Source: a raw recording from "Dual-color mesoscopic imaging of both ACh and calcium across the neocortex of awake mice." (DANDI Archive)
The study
The authors image acetylcholine (ACh) and calcium together across the dorsal neocortex of awake mice, while measuring running, pupil and facial movement, to ask how ACh release varies over space and time and how it relates to behavioural state and cortical activity.

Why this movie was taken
It is one of many recordings in a collection covering spontaneous activity, drifting gratings and air puffs; it was not chosen for what it shows. This is a spontaneous session with no stimulus. An adult C57BL/6J mouse, virally injected as a newborn, is head-fixed on a wheel and imaged through the intact skull. Left panel: ACh3.0 (extracellular ACh). Right panel: simultaneous jRCaMP1b (neuronal calcium). Both show both hemispheres, anterior up, as haemodynamically corrected dF/F, brighter being higher; midline and surroundings are masked black. Grey ranges differ: ACh -2.2 to +3.2%, calcium -3.1 to +5.9%. The clip runs 0 to 59.7 s in 200 frames, each averaging three 10 Hz frames (about 0.3 s), median filtered and smoothed. Single cells are not resolved; scale is not recorded; the picture may be rotated or mirrored. The wheel record scores locomotion at 14.8-23.7 s and 42.5-52.5 s.

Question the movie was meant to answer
How do ACh and calcium signals vary over time and across the cortex, and do they relate to each other or to the animal's running?

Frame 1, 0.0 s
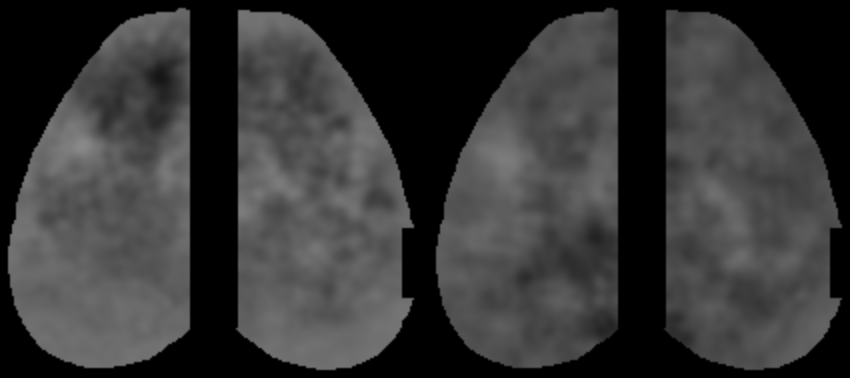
Both systems are slightly below baseline over nearly the whole cortex in a mouse that is awake but not running, since the first scored bout begins at 14.8 s. Two systems share this tissue. Cholinergic neurons of the basal forebrain send branching axons across the neocortex, and the ACh they release binds ACh3.0, a sensor built on a muscarinic receptor. Local cortical neurons, driven by thalamus and by each other, admit calcium when they fire, which jRCaMP1b reports as a population average. From other work, cholinergic axons become more active with arousal and locomotion (PMC10238096), and ACh alters cortical excitability through muscarinic and nicotinic receptors. The open question is whether release acts as one brain-wide signal or differs by area, and whether it tracks local activity.

At this moment ACh is already uneven: it is lowest in frontal, probably secondary motor, cortex, more deeply in one hemisphere, while posterior cortex lies closer to zero dF/F. Calcium, averaging about -1%, is patterned differently, with its lowest values in posteromedial cortex of that same hemisphere, probably retrosplenial and medial visual areas, and a slightly raised lateral patch further forward. The deepest lows therefore fall in different places although both signals are generally low; one frame, with imperfect haemodynamic correction, cannot show whether release and firing are independent.

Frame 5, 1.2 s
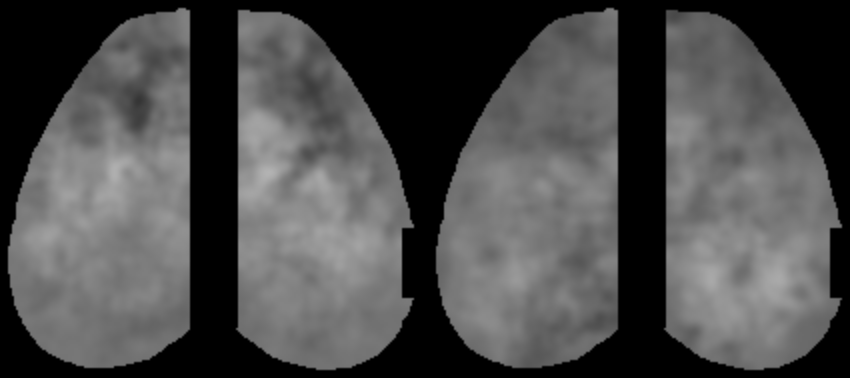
Cortical neurons become more active over about a second, and ACh climbs too, although the mouse is not running. Calcium rises in both hemispheres, with its clearest step between 0.3 and 0.6 s. By 1.2 s it is highest in posterior cortex, probably visual and parietal areas, of the hemisphere opposite the initial calcium low; that low has weakened but not vanished. This looks like a spontaneous wave of shared corticocortical or thalamocortical drive.

ACh follows a different map. It builds over 0.6-1.2 s mainly across central cortex, probably somatosensory and medial motor areas, while frontal cortex stays low and the most posterior cortex changes little. Cholinergic axons may therefore be releasing more ACh in some territories than others, perhaps during a brief arousal change or a facial movement that the wheel cannot register. The two signals overlap in time but differ in place, and their order here cannot show that ACh caused the calcium rise, since the sensors' kinetics differ.

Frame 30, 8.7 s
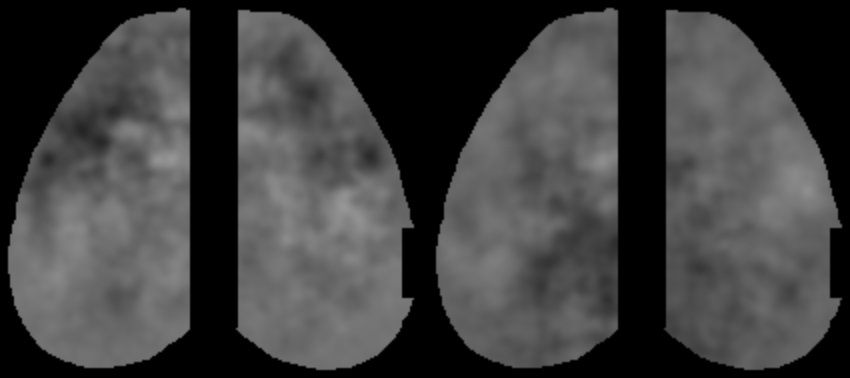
Cortical neurons keep shifting between brief regional activity patterns while the mouse stays off the run, and ACh varies mainly in the front half of the cortex. The posterior calcium rise is over by 1.5 s, and anterolateral cortex of both hemispheres, probably motor and orofacial sensory areas, becomes active at 1.8 s and again at 2.4 s. The bilateral match suggests shared callosal or thalamic drive, perhaps linked to a whisk or lick. Calcium then drops across both hemispheres by 3.6 s, partly recovers at 4.8 s, and falls again by 6.3 s. A mild rise across both hemispheres at 8.4 s lasts only one or two frames, and by 8.7 s the original posteromedial low has returned.

Frontal ACh deepens to a one-sided low at 3.3-3.6 s, nearly evens out by 6.3 s, then falls again, now more laterally. Posterior ACh changes by only about 0.1-0.2% through these calcium swings, so any local coupling there is small at rest. Regionally differing cholinergic release could explain the frontal changes, but residual blood-volume signal could also produce patchy frontal lows.

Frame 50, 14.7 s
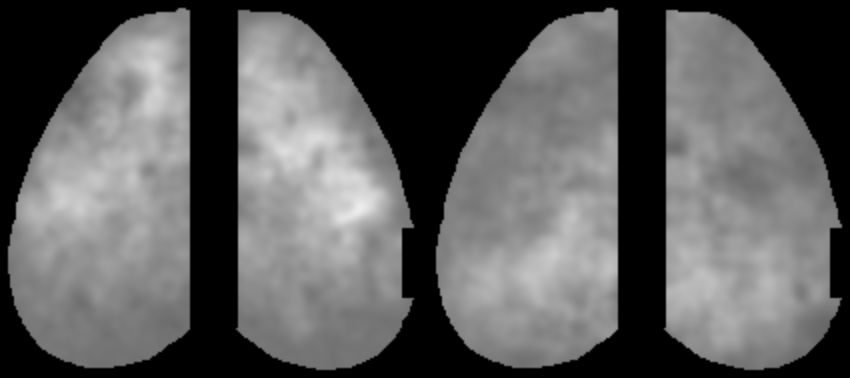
Cholinergic axons appear to release ACh across much of anterior and central cortex just as the mouse starts to run. ACh was low there at 12.6-12.9 s, near -1%. It recovers to about zero in frontal cortex by 13.5 s, over a second before the run scored from 14.8 s, and then jumps to about +1% in frontal, probably motor, and lateral, probably somatosensory, cortex of both hemispheres by 14.7 s, while posterior ACh rises little. Basal forebrain neurons probably fire more as arousal builds before the legs move; in other work whisker movement begins up to seconds before walking (PMC10238096). The 14.7 s frame averages across the scored start, so the order of the main jump and movement is not resolved.

Cortical neurons follow a partly different course. Posterior calcium is deeply low in one hemisphere at 10.2 s. Anterolateral calcium rises briefly at 11.1-11.7 s without an ACh peak, then returns from 13.2 s and strengthens alongside the frontal ACh recovery. By 14.7 s calcium is strongest in posterior, probably visual and retrosplenial, cortex on both sides. Both systems thus change state together while keeping distinct maps. A focal low shared by both sensors at 12.6 s may partly be residual blood signal.

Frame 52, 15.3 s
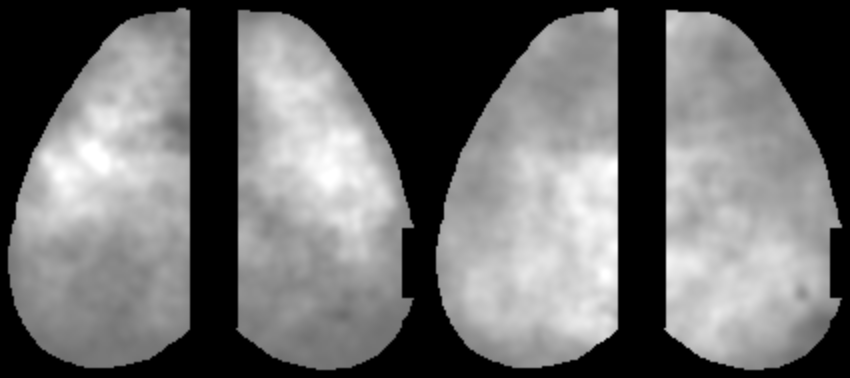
As running begins, cholinergic axons and cortical neurons both become more active, but with their strongest responses in different territories. ACh strengthens within 0.6 s in an oblique band through motor and probably somatosensory cortex of both hemispheres, reaching about 2% laterally, while posterior ACh rises only to about 0.4% and a small medial frontal patch in one hemisphere falls. The measured ACh response at run onset is therefore not uniform, whether because regional cholinergic inputs fire differently, because axon density and ACh clearance vary, or because sensor expression does.

Cortical neurons extend the posterior calcium rise forward along the midline, probably from visual and retrosplenial cortex into medial parietal and hindlimb sensory areas, where it reaches 3-4%. The rise is bilateral but somewhat stronger in one hemisphere. Frontal calcium rises at the same time but reaches only about half that size. Self-generated visual flow, limb feedback and motor-related input could all contribute. Strong posterior calcium with so little ACh signal means the two do not scale together across areas, although they begin together within the 0.3 s resolution.

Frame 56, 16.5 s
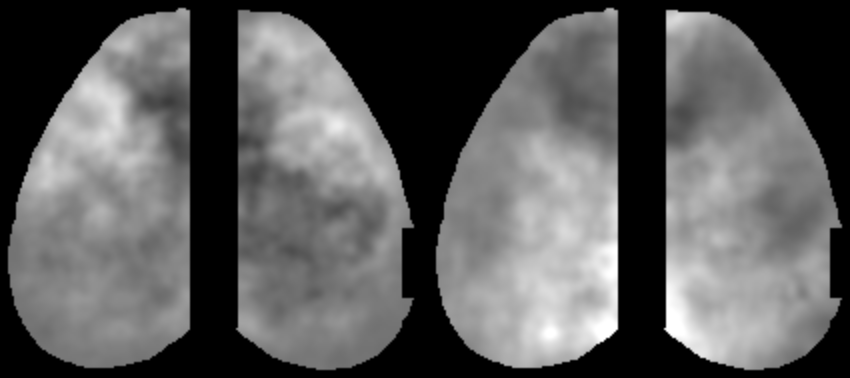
The onset burst of cholinergic release peaks and fades within about a second, although the wheel still scores running. ACh is strongest in lateral motor and probably somatosensory cortex of both hemispheres at 15.6 s. By 16.2 s it has dropped sharply, leaving only anterolateral cortex raised. Axons probably fired phasically at run onset and then slowed, while acetylcholinesterase cleared the transmitter.

Cortical neurons follow nearly in step: calcium peaks at 15.6-15.9 s across posterior and medial cortex, then weakens in parietal and somatosensory areas, persisting best in posteromedial, probably retrosplenial and visual, cortex. Sustained visual flow or locomotor input could hold it there.

Medial frontal cortex goes low in both sensors and both hemispheres, so the patch noted at 15.3 s was not lastingly one-sided. This shared low could be real quieting, but vessels dilating at run onset could leave residual absorption. The one-sided fall in central ACh is also too abrupt to assign confidently to release.

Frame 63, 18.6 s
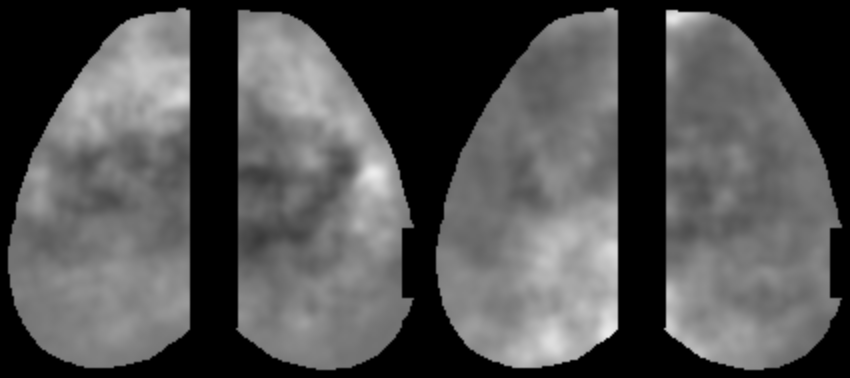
Cholinergic tone shifts toward the front of the cortex while the mouse keeps running, so the onset burst gives way to a regional pattern rather than a return to baseline everywhere. Medial frontal ACh stays low until about 17.1 s, then recovers by 17.4 s, and both frontal areas, probably motor cortex, remain moderately raised. Central, probably somatosensory, ACh falls first in one hemisphere, then the other, forming a bilateral low band by 18.6 s; posterior ACh stays near zero. Axons serving frontal cortex may keep firing while release elsewhere slows, but delayed vessel dilation could deepen the central low.

Cortical neurons become less active in central cortex, and the posterior calcium rise contracts toward probable visual and retrosplenial areas. It persists much better in one hemisphere, fading more in the one with the earlier ACh low. That match could mean shared quieting or shared residual blood signal. Frontal ACh is raised without matching calcium, so neither map simply predicts the other, and continued running does not sustain either onset pattern.

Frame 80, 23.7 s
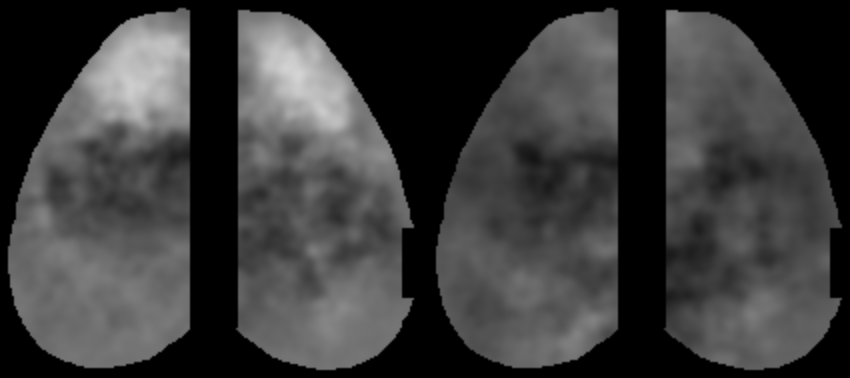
Cortical neurons quiet across most of both hemispheres as the run slows and ends, while frontal cholinergic tone stays raised throughout. Posterior calcium rises again on both sides by 20.4-20.7 s, so its one-sided fading was temporary. It then drops at 21.6 s, returns widely and briefly at 22.8 s, and falls across both hemispheres by 23.7 s, most deeply in central and medial parietal cortex. The wheel averages about 8 cm/s until 21 s but only 0.9 cm/s over 21-24 s, so waning locomotor drive, limb feedback and visual flow could withdraw this input before the scored stop at 23.7 s.

Frontal ACh, probably in motor cortex, has averaged about +1% since 17.4 s, against about -0.6% before the run. It dips in one hemisphere at 20.4-21.0 s and peaks near 1.8% on both sides at 22.5-22.8 and 23.4 s, when frontal calcium is only modestly raised or near zero. In other work, cholinergic axons in visual cortex signal running as an on-off state rather than its speed (PMC11281783); a frontal input of that kind would fit. Central ACh partly recovers, then falls abruptly into a bilateral low at 23.7 s, while posterior ACh barely changes. That low appears in both sensors, so residual blood absorption may contribute alongside real quieting.

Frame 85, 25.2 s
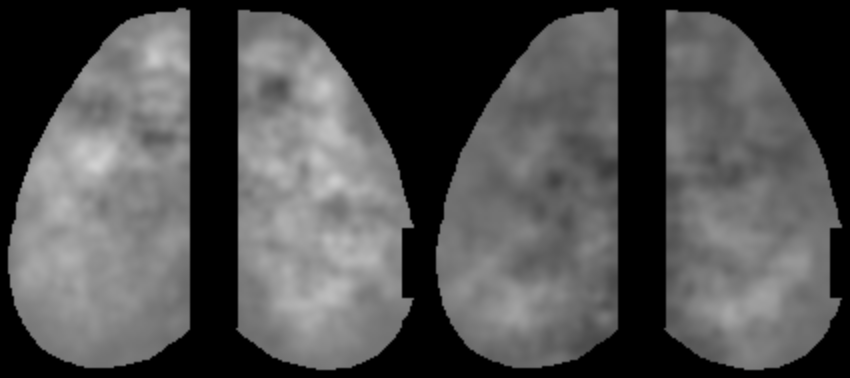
Cholinergic signal loses its strong front-to-centre contrast in the 1.5 s after the mouse stops, becoming modestly raised over much of both hemispheres. Frontal ACh, probably in motor cortex, falls abruptly from about 1.8% at 23.4 s to near zero at 24.0 s, then stays there until a partial return to about 0.5% at 25.2 s. A slowing of release as running ends is expected, but so steep a fall is shared with central cortex. Central ACh drops to about -1.5% at 24.0 s, then recovers from 24.3 s, earlier in one hemisphere. By 25.2 s even posterior ACh is slightly raised.

Central and medial parietal neurons stay quiet until about 24.3 s and then recover, while calcium rises mildly in posterior, probably visual, cortex by 25.2 s.

The central ACh dip falls within about 0.6 s, is largely gone a second later, and closely matches the calcium map at 24.0 s. ACh3.0 is expected to release ACh over seconds, so residual blood signal or brain motion probably contributes to this shared dip. The same caution applies to the rapid fading at 16.5 s, which enzymatic clearance alone may not explain.

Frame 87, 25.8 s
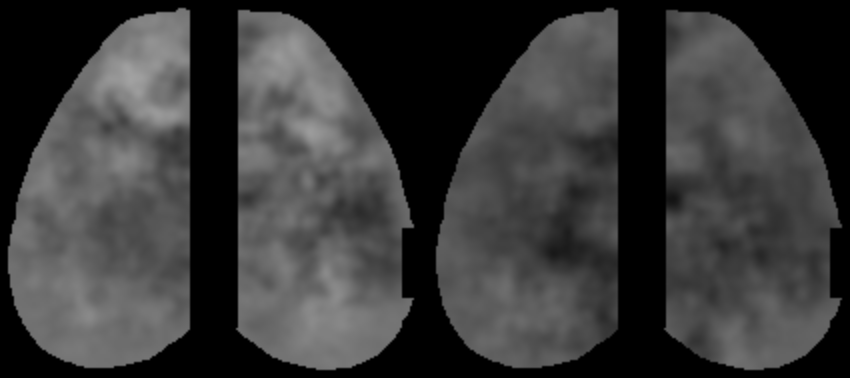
Cortical neurons quiet again about two seconds after the run ends, and the widespread ACh signal proves brief. Calcium falls first: by 25.5 s it is lower in central cortex, especially in one hemisphere, while posterior, probably visual, cortex still holds its mild rise. By 25.8 s that rise has weakened too, and calcium is lowest in medial parietal and central cortex. Loss of running-related drive may leave these neurons more prone to shared pauses, so the recovery at 25.2 s was not a settled return to baseline.

ACh stays high at 25.5 s, even strengthening in the frontal cortex of one hemisphere, then drops across central cortex of both by 25.8 s. Frontal cortex, probably motor, remains moderately raised and the most posterior cortex changes least. The apparent lag and only partly matching lows argue against one identical artefact in both sensors. Yet this ACh drop is again faster than ACh3.0 should unbind, so release slowing alone probably cannot explain it; residual blood signal or motion may contribute.

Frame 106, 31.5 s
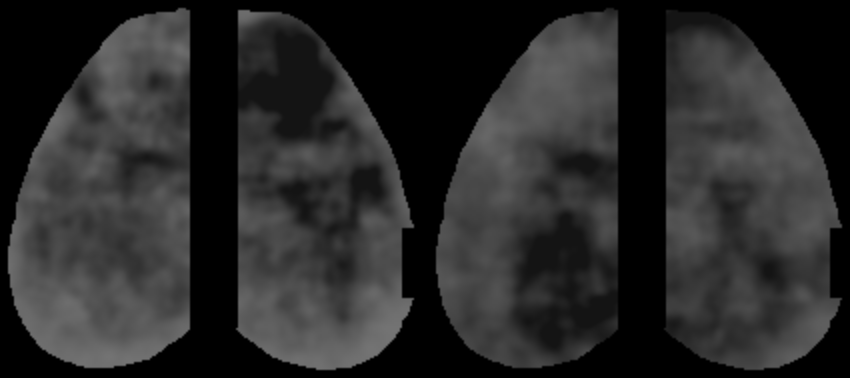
Cholinergic tone falls away over the seconds after the run, leaving frontal ACh very low in one hemisphere. ACh keeps rising a little above zero at 26.7-27.9 s, but mainly in frontal and central cortex of that same hemisphere. Between 27.6 and 29.7 s it declines through central and frontal cortex on both sides, a pace more compatible with slower release and ACh3.0 unbinding. By 31.5 s frontal ACh is near -1% in one hemisphere, not far below its pre-run level, but about -1.9% across probable motor cortex of the other, while posterior ACh changes least. The pupil is still as large as before the first run or larger, so waning arousal alone does not explain this low.

Cortical neurons also quiet. Calcium falls widely by 27.3 s, deepest in posteromedial and medial parietal cortex of both hemispheres, stays low to 28.8 s, partly recovers by 30.0 s, and falls again by 31.5 s. It is then deepest in posteromedial, probably visual and retrosplenial, cortex opposite the frontal ACh low, but frontal calcium is lower under that ACh low than on the other side.

Both signals are therefore low over most of the cortex and differ mainly in where they are deepest. The patchy, one-sided lows, which reach the display floor, may include residual blood signal.

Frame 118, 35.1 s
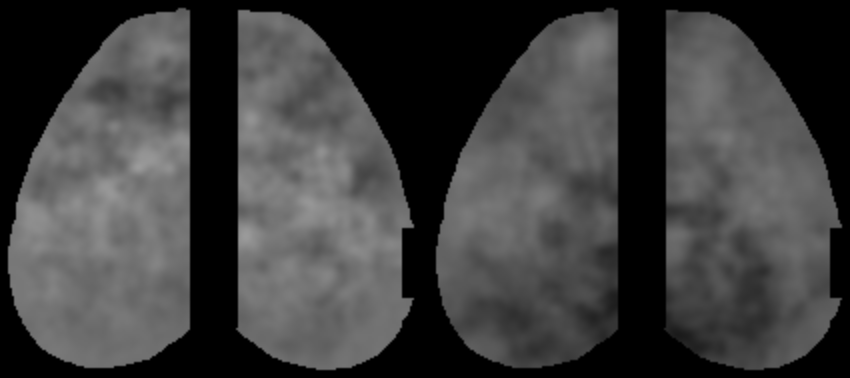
Cholinergic tone recovers while the mouse stays off the run, and posterior cortical neurons end up quieter than frontal ones. Low ACh still spans frontal and central cortex of both hemispheres at 32.1 s, deepest in the one with the frontal low. It lifts quickly by 32.7-33.0 s, nearly to zero in central cortex but only to about -1% in that frontal area. Calcium rises widely in both hemispheres from 32.4 s, one frame before most of the ACh recovery. A brief arousal change, perhaps with a facial movement, could drive both, although the depth and patchiness of the earlier low still suggest some residual blood signal.

The two systems then separate in size. Calcium falls deeply by 33.9 s, most in posterior, probably visual and retrosplenial, cortex of both hemispheres, while ACh dips only to about -0.5 to -1%. This low is more evenly bilateral than the one at 31.5 s, which fits a shared pause in thalamic or callosal drive. Both signals rise again by 34.5-34.8 s. At 35.1 s ACh is near zero through central cortex, with frontal patches lower, but posterior calcium stays low. ACh recovery in central cortex therefore does not by itself bring back posterior activity, and running is not needed for ACh to rise.

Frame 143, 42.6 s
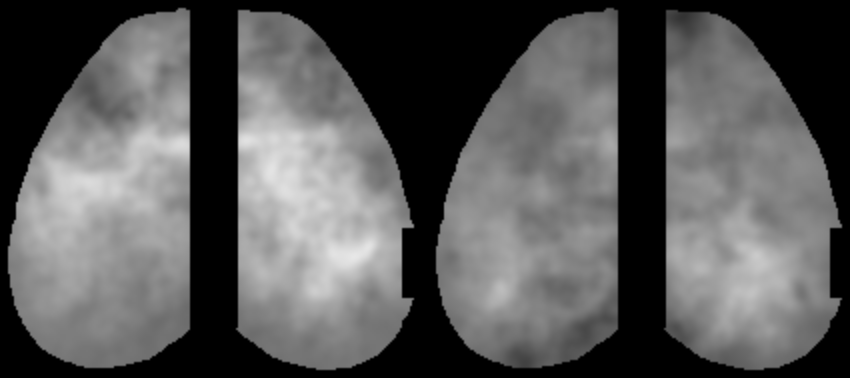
Cholinergic release surges as the mouse starts its second run, and posterior cortical neurons become active with it. Both signals step up together in the frame at 42.3 s, which spans the scored start at 42.5 s, with no resolvable lag between them. By 42.6 s ACh is high through central cortex, probably medial motor and somatosensory areas, of both hemispheres, and calcium is raised in probable visual and parietal cortex. Both responses are stronger in the same hemisphere. This broadly repeats the first onset's central ACh and posterior calcium, supporting a link with running, although frontal ACh has so far recovered less than at 14.7 s. As at 12.9 s before the first run, ACh dips just beforehand, here at 42.0 s, to about -0.6 to -0.9% in central cortex and lower in frontal cortex of one hemisphere.

Earlier, both signals dip at 36.3 s, with calcium lowest posteromedially in one hemisphere. Central ACh recovers by 39.0-40.5 s while frontal ACh stays low, and posterior calcium recovers partly at 39.3 s and falls again, so moderately raised ACh again fails to sustain posterior firing. A small, fixed lateral ACh low at 36-40 s lacks a clear calcium match; local vessel absorption may contribute.

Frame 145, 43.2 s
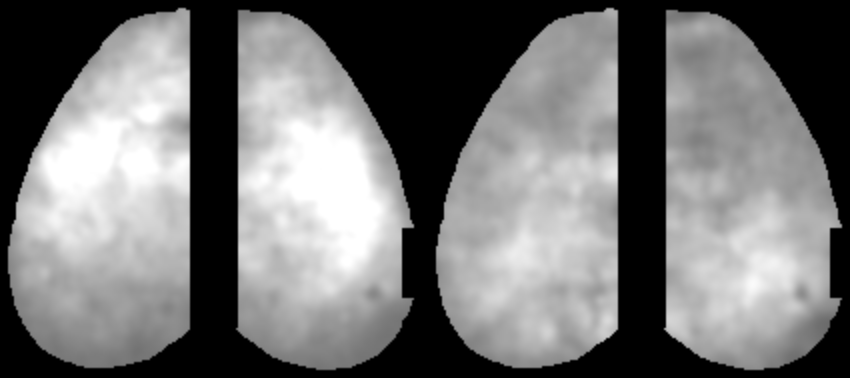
Cholinergic axons intensify their release over the first second of the second run, and the surge spreads forward and sideways from central cortex. ACh first strengthens in lateral, probably somatosensory, areas at 42.9 s. By 43.2 s it reaches the display ceiling across central and lateral cortex of both hemispheres and fills the anterolateral, probably motor, low. The limited frontal recovery I noted at 42.6 s was therefore partly a delay. As at 15.6 s, ACh continues to build after scored onset in lateral motor and somatosensory cortex, making a repeatable run-linked release pattern more likely. Saturation hides the true peak and any remaining hemispheric difference.

Cortical neurons also become more active, and the calcium response becomes more bilateral: the weaker hemisphere catches up, its posteromedial low lifts, and activity reaches medial central cortex. Frontal calcium stays modest and the strongest calcium lies behind the strongest ACh, so a shared arousal signal probably acts through regionally different inputs.

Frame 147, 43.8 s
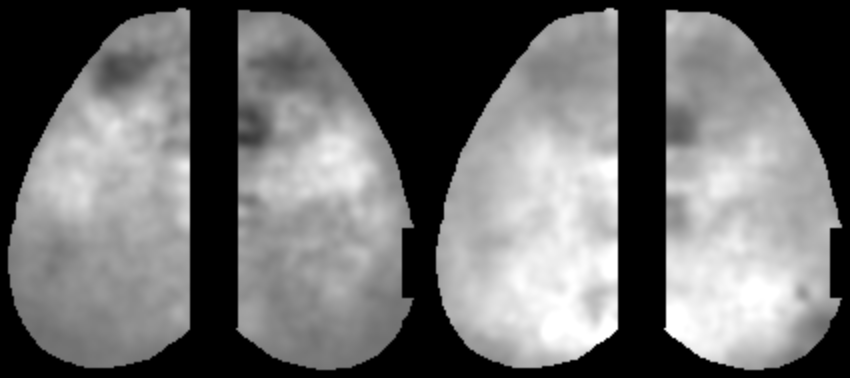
The ACh surge drops by nearly half within 0.6 s while cortical neurons become still more active, so the two systems separate early in this run. ACh retreats by 43.5 s toward lateral motor and somatosensory cortex, and by 43.8 s it is only moderately raised there, with new lows in frontal cortex of both hemispheres. An early peak and drop also followed the first onset, so the shape is tied to starting. In another recording of this mouse, an air puff without running also raised ACh sharply, and the signal halved in about a second, so a fast fall does not need locomotion. The fall is still quicker than ACh3.0 is expected to unbind. Vessels dilating with running may contribute, because haemoglobin absorbs the green ACh3.0 emission more strongly than the red emission of jRCaMP1b. A banded medial frontal low, seen in one hemisphere by both sensors, also suggests vessels or motion.

Calcium instead builds through posterior and medial cortex on both sides, reaching the display ceiling in probable visual and retrosplenial areas. Visual flow and locomotor input could recruit these neurons. At the first onset calcium peaked 0-0.3 s after ACh; here it is still rising 0.6 s after the ACh peak.

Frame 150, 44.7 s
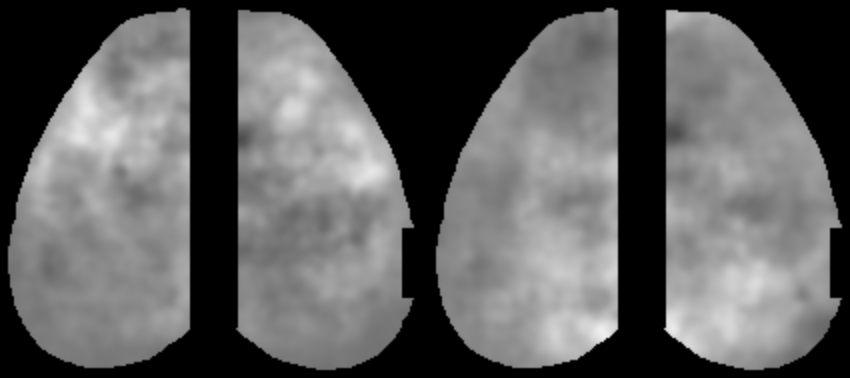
Cortical neurons step down from their onset burst about two seconds into the run, while ACh shifts toward anterolateral cortex. Calcium dips first in central and lateral areas at 44.1 s, and probable visual and retrosplenial cortex holds near its peak, above 5%, until 44.4 s. By 44.7 s it has dropped widely, but posteromedial cortex of both hemispheres is still above 3%, well over its resting level near -1.5%. The first run also contracted toward posteromedial cortex, so the strongest drive comes at onset, with visual or locomotor input perhaps sustaining the posterior remainder.

The frontal ACh lows largely lift by 44.4 s, and ACh ends near 1% in frontal and anterolateral, probably motor and orofacial sensory, cortex of both hemispheres. Frontal recovery again follows the onset drop, as at 17.4 s, without matching calcium, so cholinergic input there may persist while central ACh falls. Vessel dilation alone need not lift so soon, though it remains possible.

Small central lows at 44.7 s overlap in both sensors, so residual blood signal or motion may add to the decline. The calcium drop itself is roughly what jRCaMP1b could follow, since its signal halves in about 0.5 s in mouse visual cortex (PMC4846379).

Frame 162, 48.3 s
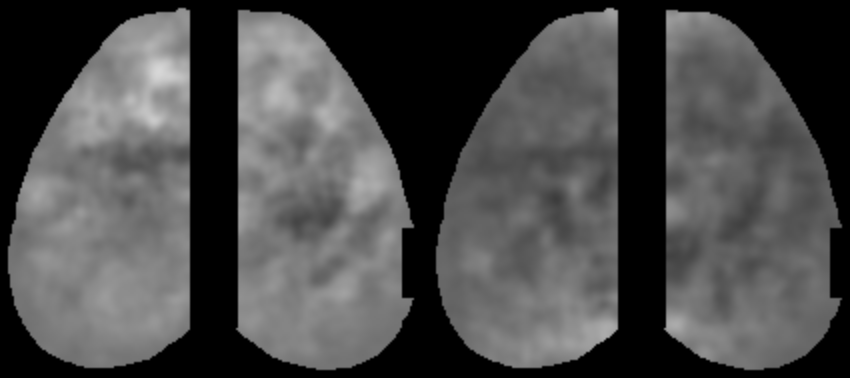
Cortical neurons keep receiving drive for about three more seconds of running, then quiet widely while cholinergic tone stays raised at the front. Calcium remains raised in medial and posterior cortex, favouring probable retrosplenial and visual areas of one hemisphere at 45.9-46.5 s. At 47.4-47.7 s it strengthens on both sides, reaching medial parietal and probably hindlimb sensory cortex. Drive is therefore renewed within the run; changing gait, visual flow or arousal could do this. By 48.3 s calcium falls to near baseline across much of both hemispheres, sparing a posteromedial edge.

ACh loses its anterolateral peak, evens out by 46.5 s, then builds through frontal and central cortex to 47.7 s, roughly as calcium renews, probably through shared arousal. By 48.3 s central ACh drops patchily, while frontal, probably motor, cortex stays raised, repeating the first run's forward bias. A banded central low shared by both sensors in one hemisphere, and the speed of both drops, suggest blood signal or motion adds to quieting; central calcium loses nearly all of its rise within 0.6 s, whereas jRCaMP1b halves in about 0.5 s (PMC4846379).

